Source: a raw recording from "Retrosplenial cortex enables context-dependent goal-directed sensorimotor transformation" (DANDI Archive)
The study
Thirsty head-fixed mice lick for water within 1 s of a brief whisker deflection, rewarded only in one of two background noises; licking after a tone is always rewarded. The authors ask how context changes the flow of cortical activity from sensation to movement, using widefield imaging and local laser silencing.

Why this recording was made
It is one of many, from awake mouse PB197, with a calcium-insensitive marker (tdTomato, inferred; the file says GFP) and probably no ChR2. Brightness changes reflect blood, movement or stray light, not calcium. One dF/F panel shows left dorsal cortex through the skull: anterior right, lateral up, midline along the bottom; the top right corner is outside the brain. Grey runs from -2.0% to +4.6%, relative to each pixel's 25th percentile; no haemodynamic correction. Pixels 27.8 µm; 0.1 s per frame (5 raw frames averaged), light smoothing, single cells unresolved. Four 5 s trials in brown noise (whisker unrewarded) are joined, so the picture jumps at 5, 10 and 15 s. Tone at 1 s (lick ~1.5 s, water); no stimulus at 6 s (no lick response); whisker at 11 s (lick ~11.9 s, no water); tone at 16 s (lick ~16.4 s, water). The blue laser is on for 1 s from each of these times: just off the left edge, except at 6 s (x 27%, y 17%). Other movements are not listed.

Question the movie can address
Without a calcium signal, does brightness change around the laser, stimuli and licks, and if so where and when?

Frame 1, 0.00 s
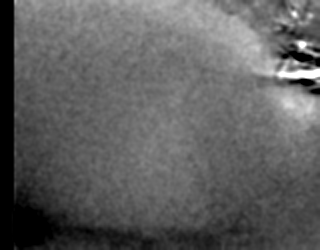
The dorsal cortex of an awake, thirsty mouse is waiting for a cue, about 1 s before the tone. Beneath the skull lie the sensory areas, including whisker cortex, and further forward the motor areas that help turn a cue into licking. Active neurons normally raise local blood flow over roughly a second. Because the marker here is calcium-insensitive (inferred to be tdTomato), spiking cannot light it up directly. Haemoglobin absorbs the light instead, so more blood generally dims the signal, and movement shifts the tissue under the camera. The recording therefore tests how much of an apparent cortical response could come from blood, movement or laser light, with opsin probably absent and silencing not expected.

Most of the hemisphere now sits close to its own low baseline, with no discrete active area. The midline is darker, most strongly at its posterior end, where the sagittal sinus and its junction with the transverse sinus probably hold more blood than at baseline; a small displacement of these vessels would look similar. The anterolateral rim is brighter, next to strong paired light and dark streaks outside the brain. Those streaks suggest displaced edges, so the rim may reflect movement or stray light rather than cortical physiology.

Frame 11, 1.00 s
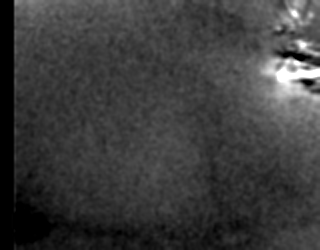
The hemisphere dims gradually before the tone, by very roughly 1% across most of the dorsal cortex. With no calcium reporter, the likeliest physiological cause is a widespread rise in blood volume, so that haemoglobin absorbs more light. In other awake-mouse recordings, arousal or small movements drive such swings over about a second, but slow drift in illumination could contribute. The tone cannot have caused a decline already under way.

The anterolateral rim falls most, from brighter than its neighbours to darker by 0.8 s. The streaks beside it hardly change over that time, which weakens the earlier idea that edge displacement explains the rim; local blood volume or changing stray light now fits better.

At 1.00 s, as the tone and laser begin, the streaks abruptly rearrange and brightness spreads into the anterior edge. That is too fast for a blood response, and suggests movement or scattered light. The posterior cortex nearest the laser shows no matching glow.

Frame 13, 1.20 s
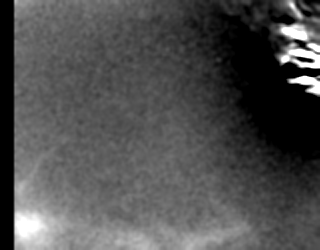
The mouse is probably starting to move after the tone, well before its lick at about 1.5 s, and that shifts tissue and blood under the skull. Within 0.2 s the posterior sinus region reverses from the darkest part of the hemisphere to the brightest, and the midline brightens along with it. Because the reversal follows vascular anatomy, the sinuses probably lost some blood or moved slightly. A thin curved line, perhaps a vessel edge, also appears nearby. The laser should have begun at 1.00 s, and this delayed, sinus-shaped brightening is a poor match for direct laser glow.

The anterolateral cortex does the opposite. A dark patch arises beside the streaks at 1.10 s, then spreads across frontal cortex by 1.20 s, falling below -2%. Vessel dilation driven by tone-evoked neurons usually takes longer, so this is probably movement or shadowing, perhaps with pressure-driven blood shifts. It is not silencing or a drop in calcium, since the marker reports neither.

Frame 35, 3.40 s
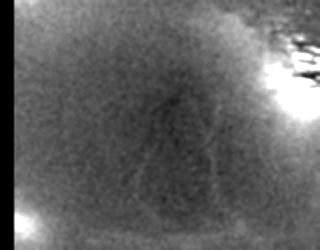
The mouse is probably still licking and swallowing its water, and two processes with different timing now separate. The frontal darkness spreads over most of the anterior hemisphere by 2.3 s, nearly clears by 2.7 s, returns at 3.0 s and becomes a strong glow at 3.4 s. Blood volume rarely reverses so steeply within 0.4 s. The adjoining streaks outside the brain change too, so jaw, snout or tongue movements are probably altering the light or shifting tissue.

Underneath, surface vessels respond more slowly. From about 2.0 s, roughly 0.5 s after the lick, a dark branching line and a paler line running toward the midline emerge faintly in central and frontal cortex. Both are clear by 2.7 s, a second pale line joins them by about 3.0 s, and all stay in place while the frontal signal reverses. The dark branches are probably arteries dilating after tone, movement and reward; the pale lines may be vessels holding less blood, or slightly displaced edges.

The posterior sinus stays bright more than a second after the laser ends at 2.0 s, further evidence against direct laser glow. The midline brightening peaks near 1.9 s, then fades.

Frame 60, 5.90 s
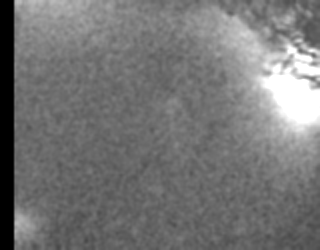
The cortex's draining veins now show a slow response to the first trial. From 3.8 to 4.6 s, the pale lines sharpen into branching veins that converge on the brightening midline, where the superior sagittal sinus runs. This continuity favours veins over the displaced edges suggested earlier. Hyperaemia after the tone, licking and reward probably flushes them with better-oxygenated blood, which absorbs less of tdTomato's red emission. Reduced venous volume could also brighten them, but in running mice pial veins dilate slightly [PMC4181491]. The darker central tissue and dark branch between them fit a raised blood volume.

The frontal glow enlarges by 4.2 s alongside changing streaks, again suggesting movement or stray light. The posterolateral corner darkens and clears repeatedly between 3.7 and 4.7 s, sometimes within 0.1 s, too quickly for vessels and so probably another movement effect.

The veins' disappearance after 5 s marks the join to another trial, not recovery. In this new trial the hemisphere brightens slightly and evenly, the sinus corner regains a faint glow, and the frontal glow shrinks. All this precedes the 6 s laser, so neither stimulus nor laser is needed to produce such changes.

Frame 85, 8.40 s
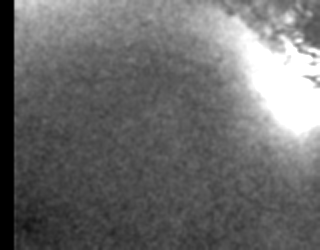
The cortex changes from brightening to dimming without a tone, whisker deflection or lick response, so the cause is probably spontaneous movement or arousal. Until 6.6 s the hemisphere keeps brightening fairly evenly, with the midline and sinus corner brightest medially, continuing the pre-laser trend. The veins seen after the first lick return faintly at about 6.4-6.8 s, so a weak version needs no lick. By 6.8 s, after the streaks rearrange, the sinus corner has fallen below its neighbours and the frontal glow has spread along the anterolateral rim. Sinus and frontal signals again move in opposite directions, the reverse of 1.2 s, suggesting that a shift in posture or pressure links them.

The wider cortex dims by roughly 1.3%, half of it by 6.8 s and the rest by 7.6 s, and stays dim. So fast a first step favours changed light or movement; a rise in blood volume fits the slower part.

The posterolateral cortex under the laser shows no discrete spot: its brightness relative to its surroundings changes by less than 0.1%. Its broad lateral brightness outlasts the light, arguing against direct glow. The reversal begins 0.2-0.3 s before laser offset at 7.0 s, so offset did not start it.

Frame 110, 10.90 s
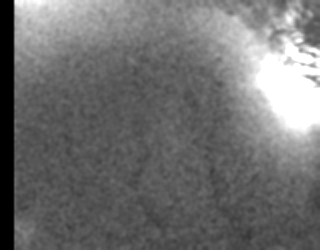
The mouse probably shifts posture or intracranial venous pressure just before the whisker cue. Through the end of the no-stimulus trial the cortex is nearly steady: the posterior sinus corner stays darker than the cortex beside it, the frontal glow stays strong, and the wider hemisphere recovers slightly by 9.6 s. After the join at 10 s, the new trial starts in much the same state, though with a different arrangement of streaks.

Between 10.5 and 10.9 s the sinus corner turns from dark to faintly bright while the frontal glow retreats, most of all along its lateral arm, and the streaks beside it rearrange. This repeats, more weakly, the sinus–frontal opposition seen at 1.2 s, now with neither cue nor laser, so neither is required.

The posterolateral corner brightened mostly at 9.1-9.8 s, before the join, and is already bright as the laser approaches. The faint dark lines in frontomedial cortex follow the veins that brightened after the first lick; now darker than the tissue beside them, they probably carry more blood or less oxygen. These pre-cue states could be mistaken for a whisker response if baseline were ignored.

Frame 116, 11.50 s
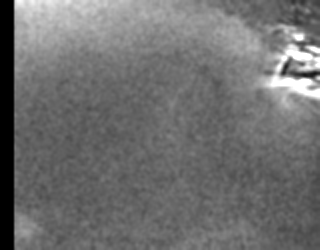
The mouse probably reacts to the whisker deflection with a quick body movement, then begins moving its mouth before the recorded lick at 11.9 s. At 11.00 s the sinus corner and midline darken sharply while the frontal glow expands, and dark vessel-like lines stand out in medial cortex. Most of this darkening clears by 11.30 s. A 0.1 s onset is too fast for vessel dilation driven by whisker-evoked neurons; a brief venous pressure rise or small tissue shift fits better. The laser starts at the same moment, but the posterior cortex nearest it darkens medially, opposite to the glow expected from stray light.

From 11.3 to 11.5 s the frontal glow collapses as the adjoining streaks rearrange, and the sinus corner brightens. The frontal loss and sinus brightening at 1.2 s also preceded a lick by about 0.3 s, so orofacial movement becomes the likelier shared cause. Whisker cortex shows no discrete patch.

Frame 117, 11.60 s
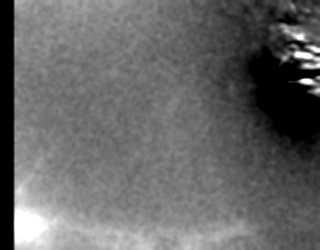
The mouse is probably launching the mouth and jaw movement for its lick at 11.9 s, and that movement disturbs light, tissue and venous blood across the hemisphere. Within 0.1 s, anterolateral frontal cortex falls below -2% as the streaks beside it rearrange, while the sinus corner saturates bright and the midline brightens along the superior sagittal sinus. A thin line, perhaps a vein edge, reappears running laterally from the corner.

This reproduces the 1.2 s pattern, again about 0.3 s before a lick, but here 0.6 s after the cue rather than 0.2 s. The pattern therefore follows the lick better than the stimulus or laser onset, and water is not needed. A sudden loss of sinus blood or a small brain shift could brighten the sinuses; shadowing probably darkens frontal cortex, since vessel dilation is too slow. In a calcium recording, this frontal drop could pass for suppressed motor cortex just before licking.

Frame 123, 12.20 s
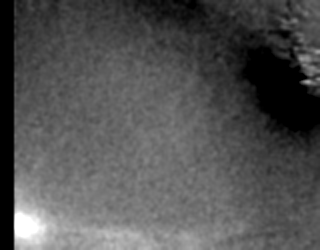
The mouse makes its recorded lick at about 11.9 s, and the orofacial movement peaks with it, then partly relaxes. The frontal darkness grows fastest at 11.7 s, is widest at 11.9-12.0 s, and has retreated to about its 11.6 s size by 12.2 s. The sinus corner and midline brighten and fade almost in step, so one mechanical event, a jaw or head movement with a venous shift, probably drives both. Rapid reversal without water strengthens that reading over vessel dilation or reward.

The lateral and posterolateral cortex starts with that event but follows a different course. It dims by about 1% at 11.6 s with the frontal drop, takes a second step at 11.9 s, and is still darkening at 12.2 s while the frontal patch recovers. Dimming therefore begins about 0.3 s before the lick and well before the laser ends at 12.0 s, so laser offset did not start it. A rise in blood volume after the whisker deflection may add to the later part. However, the abrupt first step, and darkness that is broad and strongest along the lateral rim rather than in a whisker-cortex patch, fit shadowing or movement better.

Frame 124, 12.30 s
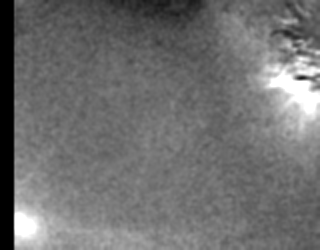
The mouse probably changes mouth, snout or head position abruptly after its lick, and the light over frontal cortex changes with it. Anterolateral frontal cortex swings from below -2% to above +4.6% within 0.1 s, while the fine streaks beside it, perhaps fur edges, rearrange. Emptying vessels could hardly produce so large and fast a reversal, and the laser ended at 12.0 s, so shifting stray light or tissue fits better. Rays spreading from the glow into the brain also suggest scattered light rather than a cortical area's boundary.

The sinus corner stays saturated, shrinking only slightly, and the midline fades a little. Frontal and sinus signals can therefore separate, which weakens my earlier view that one mechanical event drives both; a slower venous shift may sustain the sinus signal. The dark patch on the lateral rim also persists while the cortex between it and the frontal glow lightens, so a local rise in blood volume remains possible there, though lingering shadow is not excluded.

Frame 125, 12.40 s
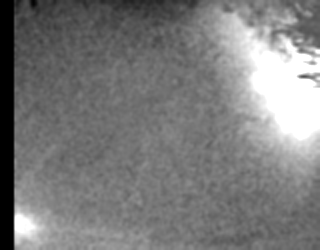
The mouse is probably still moving its mouth or head after the lick, letting more stray light onto frontal cortex. In 0.1 s the saturated frontal glow expands several-fold, reaching along the anterolateral rim and toward the midline, and the separate rays merge into a smooth halo. One dark streak outside the brain stays almost in place while its neighbours change, so altered lighting or scatter explains the growth better than a wholesale tissue shift. Neither blood flow nor the laser, off since 12.0 s, fits this speed.

The sinus corner shrinks by about a third, though its core stays saturated, and the midline fades a little more, so the venous signal now eases alongside the frontal change. Central cortex hardly changes, with no discrete patch in whisker cortex.

The lateral dark patch narrows to a thin band at the rim. So quick a retreat, partly overlapped by the glow's halo, weakens my earlier suggestion of a local blood-volume rise and favours shadow or movement.

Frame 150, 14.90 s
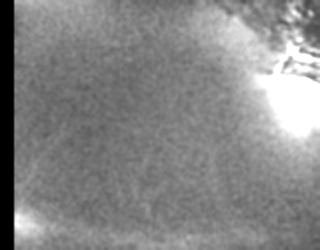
The cortex dims and recovers in quick steps after the unrewarded lick, and its draining veins show up again, weakly. At 12.7 s the saturated sinus corner falls below its surroundings and returns within 0.1 s, while the hemisphere dips about 0.5%, too briefly for vessel dilation. From 13.1 to 13.4 s the hemisphere dims again, by about 1%, as a dark zone below -2% covers the posterolateral corner. That corner mostly clears by 13.6 s, while frontomedial cortex lags until the hemisphere brightens by 14.1 s. A rise in blood volume may contribute, but steps this quick favour shadow, shift or venous pressure. The laser has been off since 12.0 s.

From about 14.0 s two pale curved veins appear in central cortex and last to 14.9 s, while the midline sinus brightens. They are about half as strong as after the first lick, and neither the dark branch nor the darkened tissue between them appears. Water is therefore not required for a weak venous change, but the fuller response may depend on drinking, the tone or more movement.

The frontal glow is broadest from about 12.8 to 13.9 s, then shrinks, probably as the mouse's posture relaxes.

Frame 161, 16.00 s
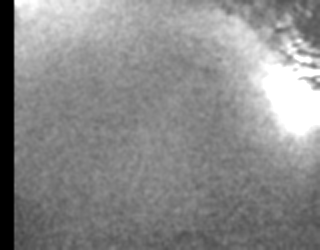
The cortex enters the last trial with its blood volume or venous pressure already shifting, before any cue. The abrupt fading of the sinus corner and midline just after 15 s mainly marks the join, not recovery. Within the new trial, the sinus corner goes from faintly bright at 15.1 s to clearly dark by 15.8 s, while central cortex brightens slightly. Blood probably collects in the sinus as the cortex holds a little less, though a small brain shift could contribute.

A pale curved line stands out in central-frontal cortex from 15.0 to 15.8 s. It follows the dark branch seen after the first lick, probably an artery, rather than either draining vein, and the veins themselves stay slightly dark. An artery holding less blood than average fits this resting, pre-cue state, the opposite of its dilation after the first lick.

The frontal glow retreats along the rim after 15.3 s without the sinus brightening, so the two are not always opposed.

By 16.0 s, as tone and laser begin, the streaks have rearranged, the sinus darkness has partly lifted and the line has faded, suggesting movement. Posterolateral cortex was already bright, so its brightness cannot be credited to the laser.

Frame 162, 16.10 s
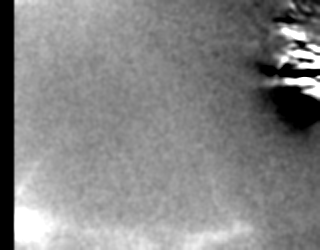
The mouse is probably starting its mouth or head movement in response to the tone, about 0.3 s before the lick. Within 0.1 s anterolateral frontal cortex swings from saturated glow to below -2%, while the streaks beside it rearrange. The sinus corner jumps to saturated brightness, and the superior sagittal sinus brightens as far as frontomedial cortex, with a curved line, perhaps a vein, beside the corner. Blood leaving the sinuses or a small brain shift could brighten them; shadowing or displacement better explains the frontal loss, which is far too fast for vessel dilation.

All three lick trials now show this pairing before the lick. In both tone trials, however, frontal darkening begins about 0.1 s after the tone, so a startle-like reaction remains possible; only the later onset in the whisker trial favours lick preparation.

Central cortex hardly changes, and the posterolateral cortex dims slightly with the laser on, opposite to direct glow.

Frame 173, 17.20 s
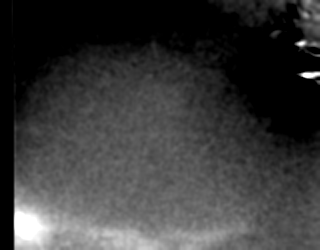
The mouse licks at about 16.4 s and probably keeps moving its jaw and head as it drinks, darkening the cortex in two phases. The frontal darkness expands by 16.3 s and retreats by 16.6 s while the sinuses stay bright, so as after 12.0 s, the two signals can separate.

The lateral rim begins to dim by 16.1 s with the frontal drop, falls fastest at 16.3-16.4 s, and keeps darkening as frontal cortex recovers. It is halfway down about 0.1 s before the lick here and in the whisker trial, although that is 0.3 s after the tone but about 0.8 s after the whisker deflection. Its dimming therefore follows licking better than cue timing.

By 17.0 s the darkness abruptly joins along the frontal and lateral rim as the streaks rearrange, fitting shadow or displacement. Laser offset coincides and could contribute, but dimming was already under way. Central cortex then loses very roughly another 1% by 17.2 s, and the sinus glow shrinks. Rising blood volume may add to this, though the speed favours changed light or movement. No discrete auditory or motor patch appears.

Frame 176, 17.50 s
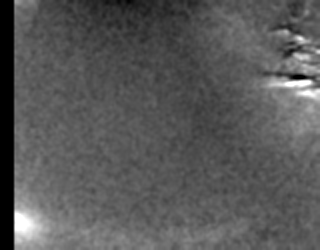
The mouse probably relaxes its jaw or head after this bout of licking, and the frontal and lateral cortex recover in two steps. By 17.3 s the posterolateral corner and much of the lateral cortex regain brightness, while frontal cortex stays below -2% and the streaks beside it barely change. By 17.4 s the frontal darkness is gone as those streaks rearrange, and the sinus corner and midline dim sharply. Vessels could hardly constrict that fast, so lifting shadow or shifting tissue fits better. The separate timing suggests that frontal and lateral dimming have partly different sources.

The sinus corner rebrightens by 17.5 s while a weak frontal glow appears, so the two signals separate again; a small brain shift or venous pressure change could flick the sinus this quickly.

Central cortex stays about as dim as at 17.2 s after the rim clears. A blood-volume rise is therefore more plausible there than I suggested, although its onset was fast. A faint lateral darkness remains unexplained.

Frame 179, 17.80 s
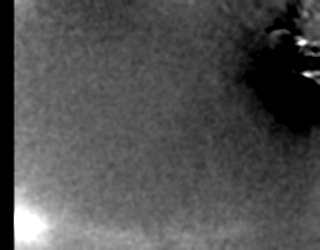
The mouse probably starts another bout of mouth or head movement while drinking, about 1.2 s after its lick, and this again disturbs the light over frontal cortex and the blood or position of the sinuses. Anterolateral frontal cortex falls from faintly bright to below -2% by 17.6 s as the streaks beside it rearrange, then the darkness grows only modestly. Shadow or displacement fits that abrupt start better than vessel dilation. The sinus corner instead enlarges steadily through 17.8 s, with the midline brightening along the superior sagittal sinus, so a slower venous shift may follow the movement.

The same pairing appeared before each recorded lick, but here it arises without a new cue and 0.6 s after the laser ended. It therefore marks movement more generally, and a startle to the tone is not required.

The lateral rim's darkness fades as frontal cortex darkens, supporting partly separate sources. Central cortex barely changes.

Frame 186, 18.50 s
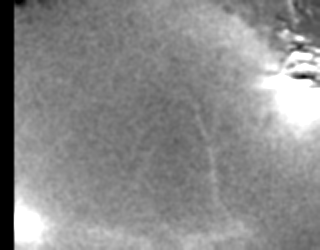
The cortex's veins respond slowly again after the lick, while movement disturbs the light over them faster. From 17.9 to 18.5 s a pale line, probably a vein draining into the superior sagittal sinus, emerges in central-frontal cortex and lengthens until it meets the bright midline. It sharpens over about 0.5 s without shifting as the frontal signal reverses, so displacement is a poor explanation. Better-oxygenated or less venous blood fits, 1.5-2 s after the lick, roughly as in earlier lick trials. Central cortex brightens modestly too, suggesting that blood volume or lighting is recovering.

The mouse probably changes mouth or head posture around 18.3 s. Frontal darkness, its extent wavering until 18.2 s, collapses by 18.4 s and becomes saturated glow by 18.5 s as the streaks rearrange, far faster than vessels react. The posterolateral corner darkens at 18.3-18.4 s and nearly clears by 18.5 s, again suggesting shadow or tissue shift. The posterior sinus stays bright throughout, so its signal does not simply oppose the frontal one.

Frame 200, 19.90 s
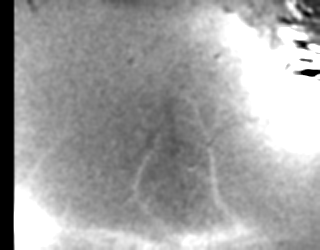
The cortex repeats its late venous response about 2.5-3.5 s after the lick, close to the first tone trial's timing. The dark branch, probably an artery, is clear again by 19.1 s, and tissue between two pale veins is darkest against its surroundings at 19.2-19.5 s, fitting increased blood volume. By 19.7 s a second, more posterior vein has sharpened and, like the first, runs to the superior sagittal sinus. Better-oxygenated or reduced venous blood could brighten both veins, and the laser has been off since 17.0 s.

The anterior vein weakens by nearly half at 19.1-19.2 s before returning, just as the sinus and midline dim, so a shared venous pressure change fits as well as displacement. By 19.9 s a dark edge flanks part of the posterior one, so slight displacement is not excluded.

The mouse probably keeps moving: the frontal glow collapses at 18.7 s, then floods the anterolateral rim by 19.4 s. The sinus strongly rebrightens by 19.9 s alongside that glow, so the two are not reliably opposed. With no calcium signal, movement and blood alone can mimic widespread, lick-timed cortical activity.

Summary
Active cortex normally draws in blood, which veins drain to midline sinuses. Here, without a calcium sensor, haemoglobin absorption, tissue movement and stray light set the brightness. The hemisphere dimmed before the first tone (0-0.8 s) and, without cue or lick response, from 6.6 s, before laser offset, so spontaneous arousal or movement suffices. About 0.3 s before each recorded lick (1.2, 11.6, 16.1 s), frontal cortex darkened while the posterior sinus and midline brightened. This was too fast for vessel dilation, so mouth or head movement, with a venous or brain shift, probably caused it; licking and chewing are strong drivers of brain motion [PMC12119086]. The pair returned without a new cue at 17.6 s. Frontal signal could reverse within 0.1 s while the sinus stayed bright (12.3 s), so the two have partly separate sources. More slowly, in both tone trials, a probable artery and the tissue around it darkened (clear by 2.7 and 19.1 s) and draining veins brightened (3.8-4.6, 18.5-19.9 s), fitting hyperaemia. After the unrewarded lick the veins brightened about half as much (14.0-14.9 s), without the arterial darkening.

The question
The movie answers partly. Brightness clearly changes without a calcium signal, by more than the display range at the frontal rim and posterior sinus, and by roughly 1% over wider cortex. The clearest changes precede licks (1.2, 11.6, 16.1 s), but the lead is not fixed. In two other recordings, one of this mouse (rec_16214346) and one of another (rec_16214279), frontal darkening began about 0.1 s after a whisker deflection or tone and 0.8-0.9 s before the lick, so it marks movement onset, sometimes cue-driven. A laser-free recording of this mouse (rec_16214333) shows the full frontal-sinus pattern about 0.4 s before an uncued lick, so neither laser nor cue is needed. At its visible site (6-7 s) the laser adds less than 0.1% over the surrounding cortex, though weak broad light or heating effects are not excluded. At 11.0 s the sinus darkens with whisker deflection and laser together, so they cannot be separated. No discrete whisker, auditory or motor patch appears; in another study, tdTomato mice likewise gave no clear whisker response but some midline and frontal signal [PMC8285666]. Four trials cannot assign causes.

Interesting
1. Veins brighten most about 2-3.5 s after licks, while a probable artery goes from paler than its surroundings before a cue (15.0-15.8 s) to darker after rewarded licks. Dilating arteries may flush veins with oxygenated blood: in running mice pial arteries dilate quickly and veins less [PMC4181491]. Confidence is moderate, because veins also brightened faintly without a lick (6.4-6.8 s) and the marker is inferred. Two-wavelength reflectance, with image registration, would separate oxygenation, volume and displacement.

2. The posterior sinus brightens before licks, perhaps because bracing or jaw opening changes venous pressure or shifts the brain. Dural vessels mostly narrow when mice run [PMC4181491], so an emptier sinus is plausible but untested. Jaw and body video with vessel tracking, comparing movements with and without licks, would test it.

3. The lateral rim starts dimming with the frontal drop (11.6, 16.1 s), is halfway down about 0.1 s before the lick, and recovers separately (17.3-17.4 s). Jaw-muscle contraction beside the skull might shade or shift it. This is a low-confidence guess; jaw-muscle electromyography with shielded illumination could test it.

